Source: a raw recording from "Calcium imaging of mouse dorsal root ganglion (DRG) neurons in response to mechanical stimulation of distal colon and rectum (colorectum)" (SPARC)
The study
The authors keep DRGs connected to the colorectum ex vivo, stimulate it mechanically (distension, or mucosal shear at 20-30 ml/min) and then chemically, and record sensory neurons in T12 to S1 ganglia to characterize their chemosensitivity and locations.

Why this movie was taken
It is one of many recordings made across ganglia, animals and stimuli, not chosen for what it shows. It is the S1 DRG of a 19.5-week female in the zymosan group (not explained in the record). The file name indicates mucosal shear, fluid flow along the colorectal lining; onset times are not recorded. VGLUT2 neurons express the calcium sensor GCaMP6f (brighter when calcium rises); only a small share serve the colon. Widefield. Top: fluorescence as deposited, reduced in size. Bottom: same field, aligned, each spot's rise over baseline relative to its surroundings (black none, white 4%), lightly smoothed; it hides field-wide changes, and focus shifts, movement, debris or dust can light it up. 175 frames, 0 to 34.8 s, one in 12 of 2100 kept, so brief events may be missed. The record's frame rate and pixel size do not fit this file; scale unknown.

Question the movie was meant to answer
Do any neurons in this ganglion change their calcium signal during mucosal shear, and if so which, when and where?

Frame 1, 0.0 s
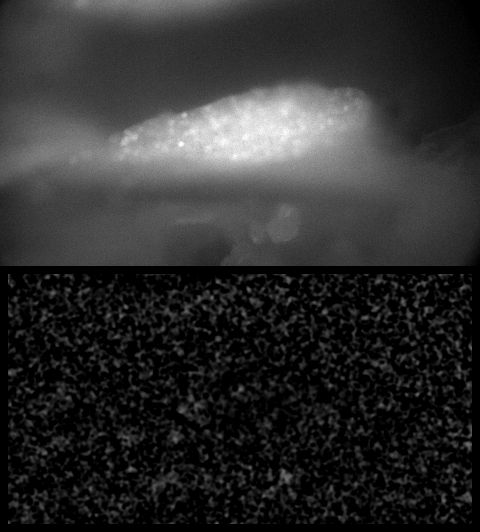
The S1 dorsal root ganglion is a packed cluster of sensory cell bodies, and here it appears as a tapering body of many small round somata, probably narrowing into nerve or root at its ends. Each neuron sends one axon branch to the periphery and one to the spinal cord. A few of these neurons reach the colorectum through, most likely, the pelvic nerve. In other work, force on such endings opens mechanically gated channels. The resulting spikes travel up the axon and can invade the soma, where voltage-gated channels admit calcium, GCaMP6f brightens within a fraction of a second, and the signal decays more slowly. The experiment asks whether fluid shear along the mucosa recruits any of these cells. Most neurons here should serve other targets, so sparse responses, or none, would be expected.

For now the ganglion looks quiet. Somata differ in resting brightness, with a few standing out toward the tapered end, but this could reflect sensor expression, depth, or raised calcium in stressed cells as easily as activity. The rise-over-baseline map shows no distinct soma-sized signal; its faint patches barely exceed the noise, and some lie outside the ganglion, so they are not evidence of firing.

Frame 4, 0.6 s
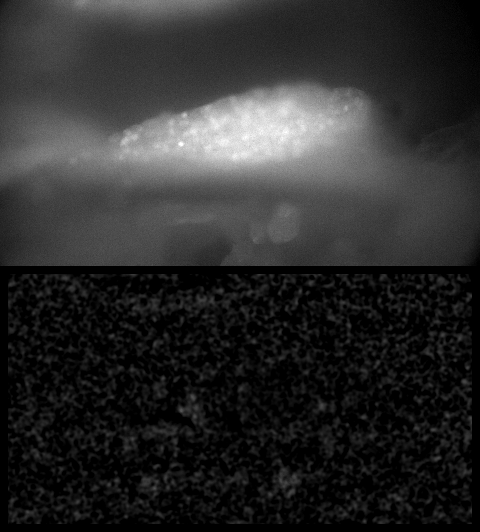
One neuron in the middle of the ganglion may be finishing a calcium load as this first half second passes. A compact, soma-sized spot stands about 1-2% above its surroundings at 0.2-0.4 s and is weaker by 0.6 s. A soma clearing calcium after spikes fired before the recording began would fade like this; it is small, and the onset was not recorded, so I treat it as a probable remnant and not as a response.

The map's broadest patch lies beside the brightest soma toward the tapered end. It is larger than a single cell body, very faint and bordered by a dark edge, as expected if a bright cell sits slightly offset from its baseline position. A similar patch sits on the rounded tissue outside the ganglion, where no DRG somata are expected. Slight displacement or focus change explains these two better than spiking.

In other work, one spike raises GCaMP6f in a DRG soma by about 3% or more and the signal is back to baseline in 1-2 s (PMC6513768), so a fresh response should leave a brightening spot. None appears. Because shear onset is unknown, this may simply be pre-stimulus baseline.

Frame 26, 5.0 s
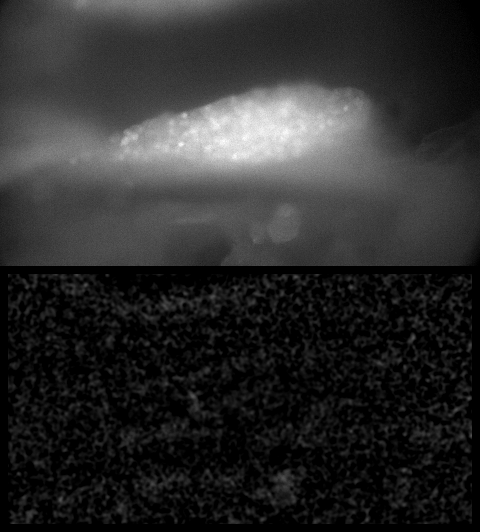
The ganglion gives no new convincing calcium response over these four seconds. The faint spot in its middle fades to baseline by about 1.4 s, which is how a small residual load leaving one soma would end. The patch near the brightest soma weakens but does not disappear, while the patch on the rounded tissue outside the ganglion persists throughout. A steady, weak signal where no sensory somata are expected does not behave like spike-driven calcium entry, so slight displacement or defocus remains likelier.

A small smear also flickers at the blunt end, at about 3.0-3.6 s and again near 4.8 s. It lies just beyond the ganglion's edge, over no visible soma, so I would not read it as a neuron.

The brightest soma looks dimmer and less sharply defined now than at 0.6 s. Falling calcium could do this, but its sharpness varies between moments, so a small focus or position change is more likely.

Any other colon afferents here are either not yet stimulated, not sensitive to this shear, or firing too sparsely to raise somatic calcium detectably. Without an onset time, the movie cannot separate these.

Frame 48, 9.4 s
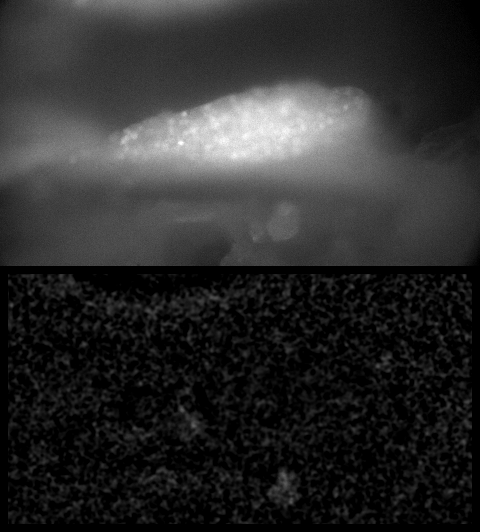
The ganglion is tugged repeatedly while its neurons give no convincing calcium response. It jerks sideways and springs back at about 6.0, 7.2, 8.4 and 9.4 s, by up to roughly a tenth of a soma width, and the rounded tissue outside moves less than half as far. So the tissue itself is being pulled, not the whole image shifting. Pulses about 1.1 s apart could come from flow, from gut contraction or from handling of the preparation; this does not establish shear onset.

The spot at the blunt end follows these tugs. It appears at 6.4 s, is gone by 7.0 s, returns strongly at 7.6-8.0 s, nearly vanishes by 8.4 s, and peaks again at 8.8-9.0 s, each time about half a second after a jerk. Spikes in a soma could produce repeated transients, but the spot lies just beyond the ganglion's edge with no cell body beneath it and changes outline each time, so a moving edge or drifting debris explains it better.

The patch beside the brightest soma comes and goes without taking the shape of a cell, and the outside tissue keeps its weak signal. A trace in the middle of the ganglion near 8.0 s barely exceeds noise during the tugs, so I do not count it.

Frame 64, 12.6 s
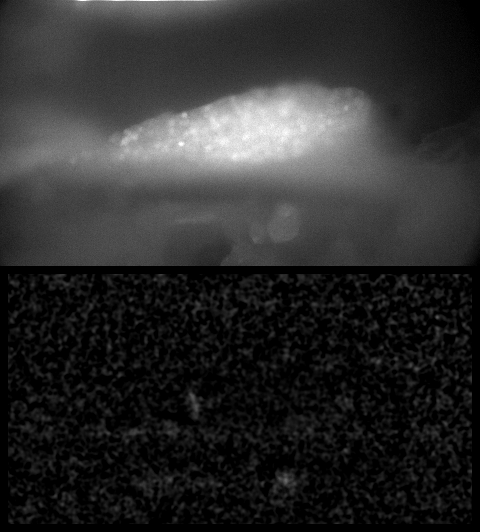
The ganglion still shows no convincing somatic calcium response, and its faint signals again behave like tissue movement. The patch beside the brightest soma fades by 10.4 s, then from about 12.0 s a narrow streak appears along that cell's flank. Calcium entering a spiking soma should fill a compact cell body, whereas a streak bordering a bright cell is what a slight sideways shift or tilt would leave. An axon segment could also look thin, but no such process is visible there.

The blunt-end spot returns at about 9.8 s, again just after a tug, weakens, reappears faintly at 10.4 s and sinks into the noise by about 11.5 s, with a bare trace near 12.0 s. Its pulses die away as the tugging itself dies down after about 10 s. That shared timing, and the absence of a cell body at the ganglion's edge, favour movement or debris over repeated firing. The settling means that the pull on the preparation has eased, but whether flow has started or stopped cannot be told from it.

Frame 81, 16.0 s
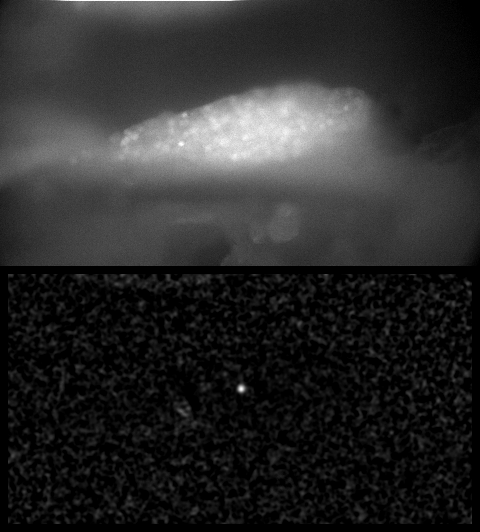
One sensory neuron now gives the first strong calcium response. A compact, soma-sized spot in the middle of the ganglion is absent at 12.6 s, just visible at 12.8 s and strong by 13.8 s. It peaks near 14.0 s at about 5% above its surroundings, then sags to about 3% by 15.8-16.0 s. It stays in place, has no dark flank and rises alone among quiet neighbours while the field's overall light is steady and the ganglion nearly still, so local calcium entry explains it better than tissue shift.

Spikes probably invaded this soma and opened its voltage-gated calcium channels. The climb takes more than a second, and the signal lasts over three. In this kind of preparation a single spike's signal is usually gone in 1-2 s, and transients begin to sum once firing exceeds about 0.5 Hz (PMC6513768), so a train of spikes is more likely than one. Out-of-focus light from other cells dilutes the signal, so its size cannot be turned into a spike count.

The cell may be a shear-sensitive colon afferent, with the others silent because they serve other targets. Spontaneous firing remains possible, because stimulus onset is unknown.

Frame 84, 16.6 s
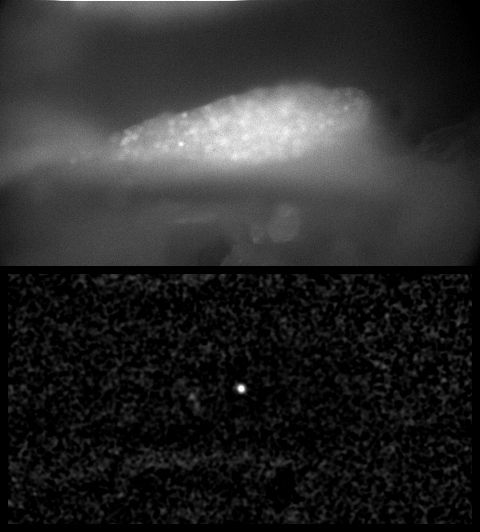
The responding neuron takes in calcium again before clearing the first load. Its signal, down to about 3% above the surroundings at 15.8-16.0 s, jumps to about 5% at 16.2 s and holds near there through 16.6 s, in the same place. A rise within about 0.2 s that interrupts a decline fits fresh spikes invading the soma and reopening its calcium channels, so slow clearance alone no longer explains the long signal. Ongoing or repeated bursting is more likely, as a slowly adapting afferent under sustained force might do, though spontaneous bursting would look similar. The spot's apparent growth on the map is more of a brighter, blurred signal reaching the ceiling, not a swelling cell.

The whole field, tissue-free surroundings included, loses about 4-5% of its light from 16.0 s, and with it a weak band appears below the ganglion while the rounded outside tissue darkens on the map. A loss shared by tissue and empty bath belongs to the light path, not to calcium or to a moving ganglion. The neuron's jump comes one step after that loss began, but no other soma jumps with it, so recruitment remains limited to one detectable cell.

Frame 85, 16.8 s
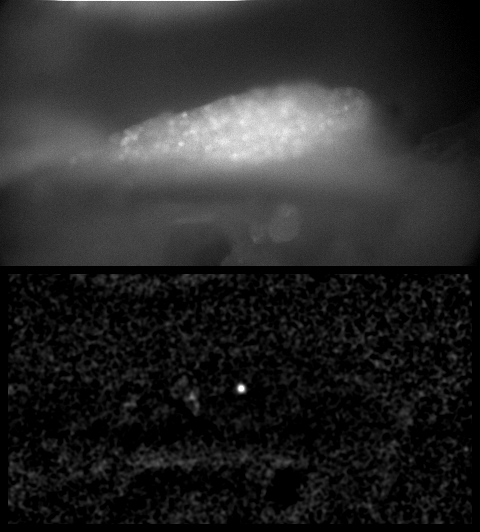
The responding neuron holds its raised calcium while the light over the whole field drops. Its spot stays compact, in place and near the map's ceiling, with no clear change in 0.2 s. That is too short to tell continued spiking from slow clearance of the last load.

In the same interval the ganglion, the outside tissue and the empty bath all dim by roughly another 5%. Where haze makes up most of the light the loss is larger, which is enough to leave a clearer band below the ganglion, dark outside tissue and faint signals over bright somata on a map of local contrast. The brightest soma also blurs and the patch beside it strengthens, so a small shift or focus change may accompany the dimming. None of these changes is compact and soma-shaped, so they are not several neurons firing.

The responder itself barely stands out from its neighbours at rest, and a change in haze should alter such a cell's contrast very little. Its signal is therefore still best read as calcium entry in that cell. The cause of the dimming is unknown and does not date shear onset.

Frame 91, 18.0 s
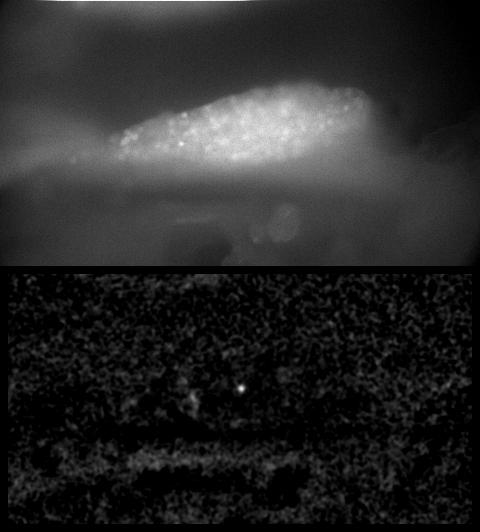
The responding neuron is now clearing its calcium faster than it admits it. Its signal peaks near 17.0 s at almost 6% above the surroundings, the highest so far, then falls to about half of that between 17.2 and 18.0 s without a new upstroke, though it remains well above its neighbours. This smooth decline suggests that the burst has slowed or stopped, leaving pumps in the plasma membrane and ER, and probably mitochondria, to remove the load. If shear is still running, the afferent may be adapting; if it has ended, this is simply recovery.

The field stays dim but its light is steady from about 17.2 s, so dimming does not explain the fall. Focus loss is also a weaker explanation, because the brightest soma sharpens while this neuron fades, although the two may lie at different depths. A broad, very faint patch appears toward the blunt end from about 17.4 s, but it lacks a compact soma shape and accompanies the dimming, so I would not count a second responder.

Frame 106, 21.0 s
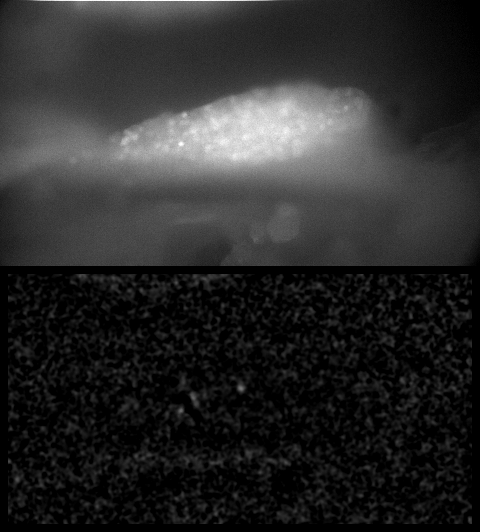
The responding neuron admits a third load of calcium, then clears most of it. Its signal fades to about 3% above the surroundings by 18.2-18.4 s, regains strength by 19.0 s, peaks around 19.6-19.8 s near 5%, then drops through 20.2 s to a faint remnant at 21.0 s. The rebound indicates that the decline at 18.0 s was a pause, not the end of firing. Repeated bursts, each followed by calcium extrusion and uptake into stores, fit this better than one slow transient. They could reflect fluctuating force on a colon ending or intrinsic bursting.

The field's light is low but steady from 18.0 to about 20.6 s, so both the rebound and the first half of the last fall belong to the cell. Light then begins to return between 20.6 and 21.0 s, and the band below the ganglion starts to fade with it, while the brightest soma sharpens. This could slightly alter the last part of the neuron's drop, but not produce it. No second neuron joins convincingly.

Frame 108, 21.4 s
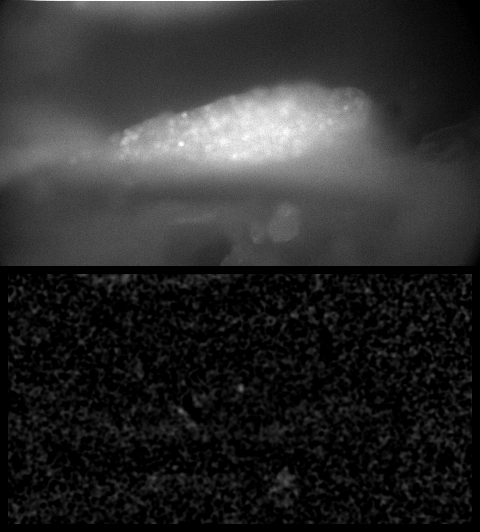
The responding neuron keeps a small calcium residue and adds no clear new load. Its spot stays in place, weak at 21.0-21.2 s and perhaps slightly smaller and dimmer by 21.4 s. After the sharp drop before 21.0 s, this slow tail is what the last of the calcium leaving the cytosol, and unbinding from GCaMP6f, would look like. Sparse residual firing could also hold it there, and 0.4 s is too short to decide.

The light over the whole field recovers to its earlier level in the same interval, so the band below the ganglion fades and the rounded outside tissue regains its faint signal on the map. Beside the brightest soma, one flank patch weakens while a thin streak lengthens on the opposite side of the dark gap. A signal swapping flanks points to a small displacement or tilt, not calcium entering cells. The neuron does not rebound with either change, further separating its response from them. No second cell is recruited.

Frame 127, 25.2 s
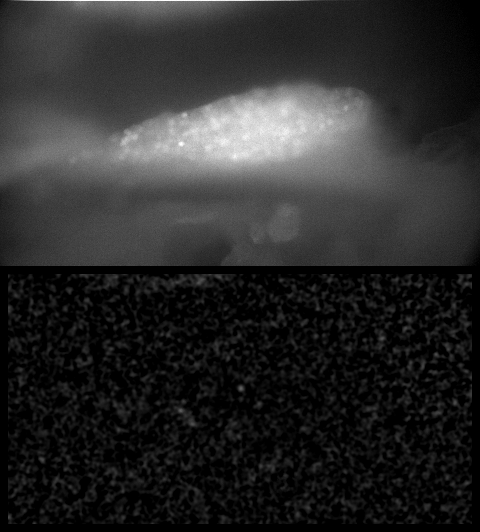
The responding neuron clears its calcium, then admits a fourth, smaller load. Its spot is lost in the noise by 22.0-22.2 s, so the residue at 21.4 s was probably the end of a decline, not sustained firing. It reappears by 22.4 s in the same place, is strongest at about 23.2 s at roughly half its earlier height, is faint at 24.0 s and is gone by 24.6 s. A return from near baseline needs new calcium entry, probably from a shorter burst with fewer spikes. Waning bursts could mean an adapting ending or a weakening stimulus, but irregular spontaneous firing fits too. A fifth, weaker rise peaks at 25.0 s; it began before the field's light drops again at 25.2 s, so it is probably a small real load.

A second neuron may join briefly. A compact spot, a few soma widths from the responder toward the blunt end, emerges weakly from about 22.2 s, is clearest at 23.8 s at just under 1% above its surroundings, and is gone by 24.4 s. The light is steady and no bright edge lies there, so movement is a poor explanation; it is far weaker than the responder and might be noise, so I count it only as a possible second cell.

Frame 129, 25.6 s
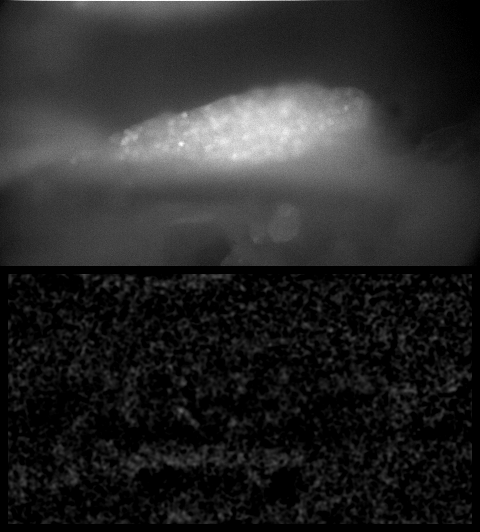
The responding neuron loses its last small calcium signal within 0.4 s. Its spot, weak at 25.2 s, is fainter at 25.4 s and barely separable from noise by 25.6 s, with no new upstroke. A load of this size probably reflects only a few spikes, and such quick clearance fits GCaMP6f kinetics.

The light over the whole field drops again by about 5% as the spot fades: the band below the ganglion reappears at 25.4 s and strengthens by 25.6 s, while the rounded tissue beyond it darkens on the map. The spot's decline had already begun, and similar dimming around 17-20 s accompanied a strong spot, so this change does not by itself create or abolish the neuron's signal. The streak beside the brightest soma persists as before, and no second neuron is recruited in this interval.

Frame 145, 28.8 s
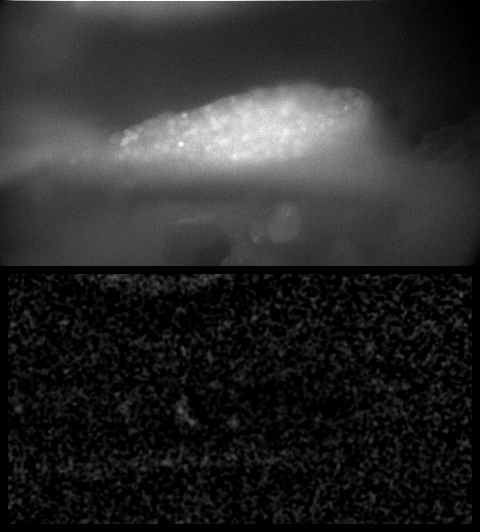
The responding neuron is quiet for most of these three seconds but probably takes in one more small calcium load. A faint compact spot returns at its position at about 27.0 s, is strongest at 27.2 s and is lost by 27.8 s, about as weak as the rise near 25.0 s. The field is dim but its light is steady then, so the lighting does not explain it. The loads now come about two seconds apart and stay small, with nothing more by 28.8 s. Adaptation of the ending, a weakening stimulus or an intrinsic burst run dying away would all fit, and a few isolated spikes could still go undetected.

The other signals follow the dimming or small movements. The signal at the brightest soma alternates between a small spot and a flank streak. Faint patches over the bright somata at the tapered end and at the bright lower-margin cell appear together with the band below the ganglion, as expected when lost haze raises the contrast of every bright cell. The band weakens by 28.8 s as the light begins to return, so I count none of these as a second responder.

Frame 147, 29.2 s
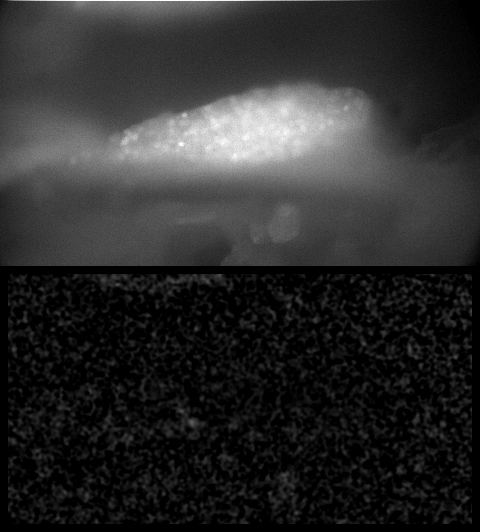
The responding neuron stays silent, with no new calcium load at its position in the middle of the ganglion. That extends its quiet period by only 0.4 s, so it adds little to the case for waning bursts and cannot tell adaptation from a stimulus that has ended.

The ganglion's other faint signals fade together as the light over the whole field returns to near its earlier level. The streak at the brightest soma loses most of its upper part, over the cell itself, and keeps a weak remnant on the flank, which may be a small lasting displacement. The spot at the bright lower-margin cell weakens, the band below the ganglion fades and the rounded tissue outside regains a weak signal. Two neurons clearing small calcium loads at once could look similar inside the ganglion, but would not explain the changes outside it or in the empty bath. The lower-margin cell therefore remains uncounted, and one neuron is still the only convincing responder.

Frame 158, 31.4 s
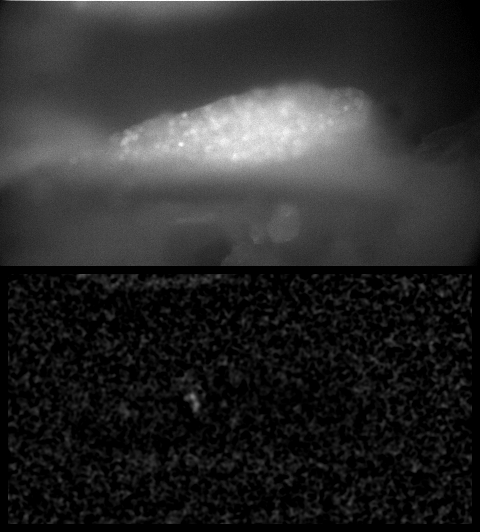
The responding neuron stays silent, with no calcium load returning in the middle of the ganglion. Its quiet period is now about four seconds since the small rise at 27.2 s, roughly the longest gap between its earlier loads. That begins to suggest that the burst run has ended, though adaptation, a stopped stimulus and the end of intrinsic firing remain equally possible.

The only signal of note in the ganglion lies beside the brightest soma. The faint patch below its flank disappears, and by 30.0 s a narrow streak with a dark edge appears higher up, as a slight displacement or tilt would leave. The streak then strengthens between 31.0 and 31.4 s into a shorter, brighter, two-lobed spot, just as the light over the whole field starts to fall again, which by itself raises the contrast around bright cells. A neighbouring soma admitting calcium could begin this way, but the shape is irregular and grows from the earlier streak, so I would not count a second responder.

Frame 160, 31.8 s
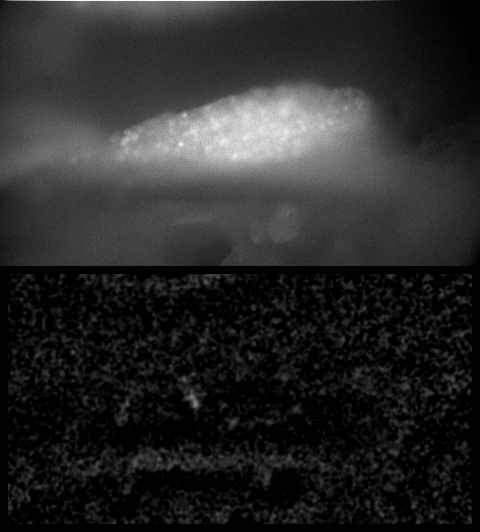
The light over the whole field drops again, and the possible second responder beside the brightest soma looks more like a by-product of that and of a small offset than a neuron taking in calcium. The two-lobed spot stops strengthening. It stretches back into a slanted streak along that cell's flank by 31.6 s and is little changed in strength at 31.8 s. Calcium loading a neighbouring soma should have filled out a stable, rounded cell body, although a weak, brief response beneath these signals cannot be excluded.

Over the same steps, the band below the ganglion returns and strengthens, the rounded tissue beyond it darkens on the map, and faint traces appear along the cluster of bright somata at the tapered end and at the lower-margin cell. Neurons firing together could explain the traces inside the ganglion, but not a dimming of about 6% that the empty bath shares. Losing haze raises the contrast of all bright cells at once, which is the simpler account. The responding neuron shows no new load.

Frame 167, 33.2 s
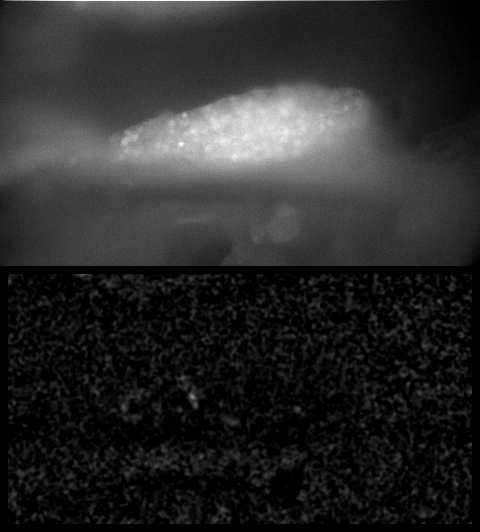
The field's light begins to recover and no neuron shows a clear fresh calcium load. The band below the ganglion stays strong to about 32.8 s, then fades by 33.2 s. The dark area beyond it fills in over the same steps, and the faint traces over the somata at the tapered end and at the lower-margin cell also weaken, as expected if one change in lighting produced them all.

The streak beside the brightest soma does not follow the band. It persists at similar strength along the same flank, so the lighting alone cannot account for it. A neighbour holding raised calcium could do this, but the signal stays narrow and slanted, with neither a rounded soma outline nor a clear rise and decay. A lasting small offset of that bright cell from its baseline position remains more likely.

The earlier responder shows no distinct new burst up to 33.2 s and remains the only convincing responder.

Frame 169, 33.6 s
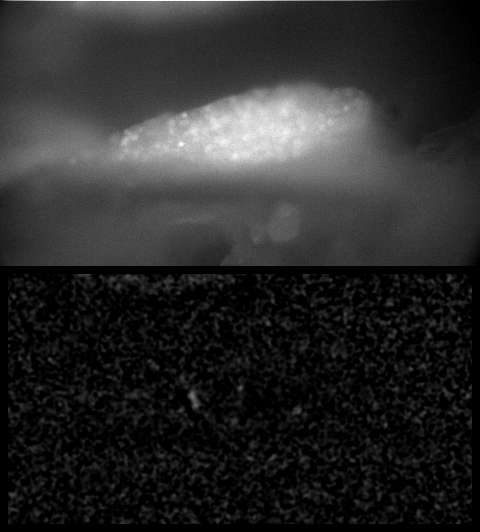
The earlier responder may take in one last small calcium load. A tiny compact spot emerges by 33.4 s, exactly where that neuron lies in the middle of the ganglion, and is still there at 33.6 s, weaker than its rise near 25.0 s. Its exact position, after about six silent seconds, makes a few spikes in that cell more likely than chance noise, but the field's light is changing at the same time and the signal is close to the noise, so I would not call it a renewed burst.

The light over the whole field keeps recovering: the band below the ganglion survives to 33.4 s and is fading by 33.6 s, as the dark area beyond it fills in. The lower-margin cell keeps only a weak trace, which fits fading contrast better than several neurons clearing calcium together.

The streak beside the brightest soma outlasts the band, only losing its faint upper part. A neighbour with slowly clearing calcium could persist like this, but the remaining signal is still narrow and dark-edged, so a residual offset of that bright cell remains likelier.

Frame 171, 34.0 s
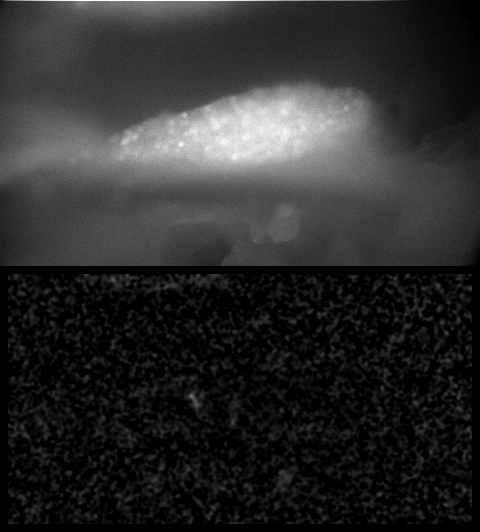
The earlier responder clears its tiny last signal, and no neuron takes in a detectable new calcium load. The spot at its position, just above noise at 33.6 s, weakens at 33.8 s and is lost by 34.0 s. A few spikes could leave so brief a trace, and nothing followed them, so this does not restart the burst run.

The streak beside the brightest soma thins and dims slightly by 34.0 s, and the brightest soma itself looks a little softer, while the rounded tissue outside the ganglion regains a faint signal as the field's light returns. A neighbour slowly clearing calcium could also fade, but it should do so as a rounded cell body. A small tilt or focus change remains the simpler account for the streak, and one neuron is still the only convincing responder.

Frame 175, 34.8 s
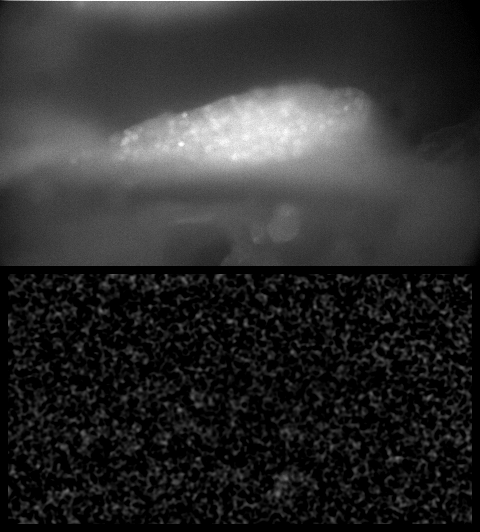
The ganglion ends the recording with no neuron taking in a detectable calcium load. The streak beside the brightest soma lasts through 34.6 s and is no longer distinct at 34.8 s. The last map is grainier and the field's light rises in the same step, bringing back the faint signal on the outside tissue, so this abrupt loss says little about calcium; the streak's narrow, dark-edged form remains the better reason to read it as displacement.

Over the whole movie, one neuron in the middle of the ganglion gives a convincing response, with about four calcium rises between 12.8 and 24 s, the last of them smaller. Weak rises follow near 25.0, 27.2 and 33.5 s, and a fading trace at the very start suggests that it had also fired before recording began. It may be a shear-sensitive colon afferent whose response waned, but signals before and after the main run make ongoing, spontaneous firing a serious alternative. One other cell, nearer the blunt end, may have flickered at 23.8 s. Silence elsewhere fits sparse colon innervation of S1, though brief or weak firing could have been missed.

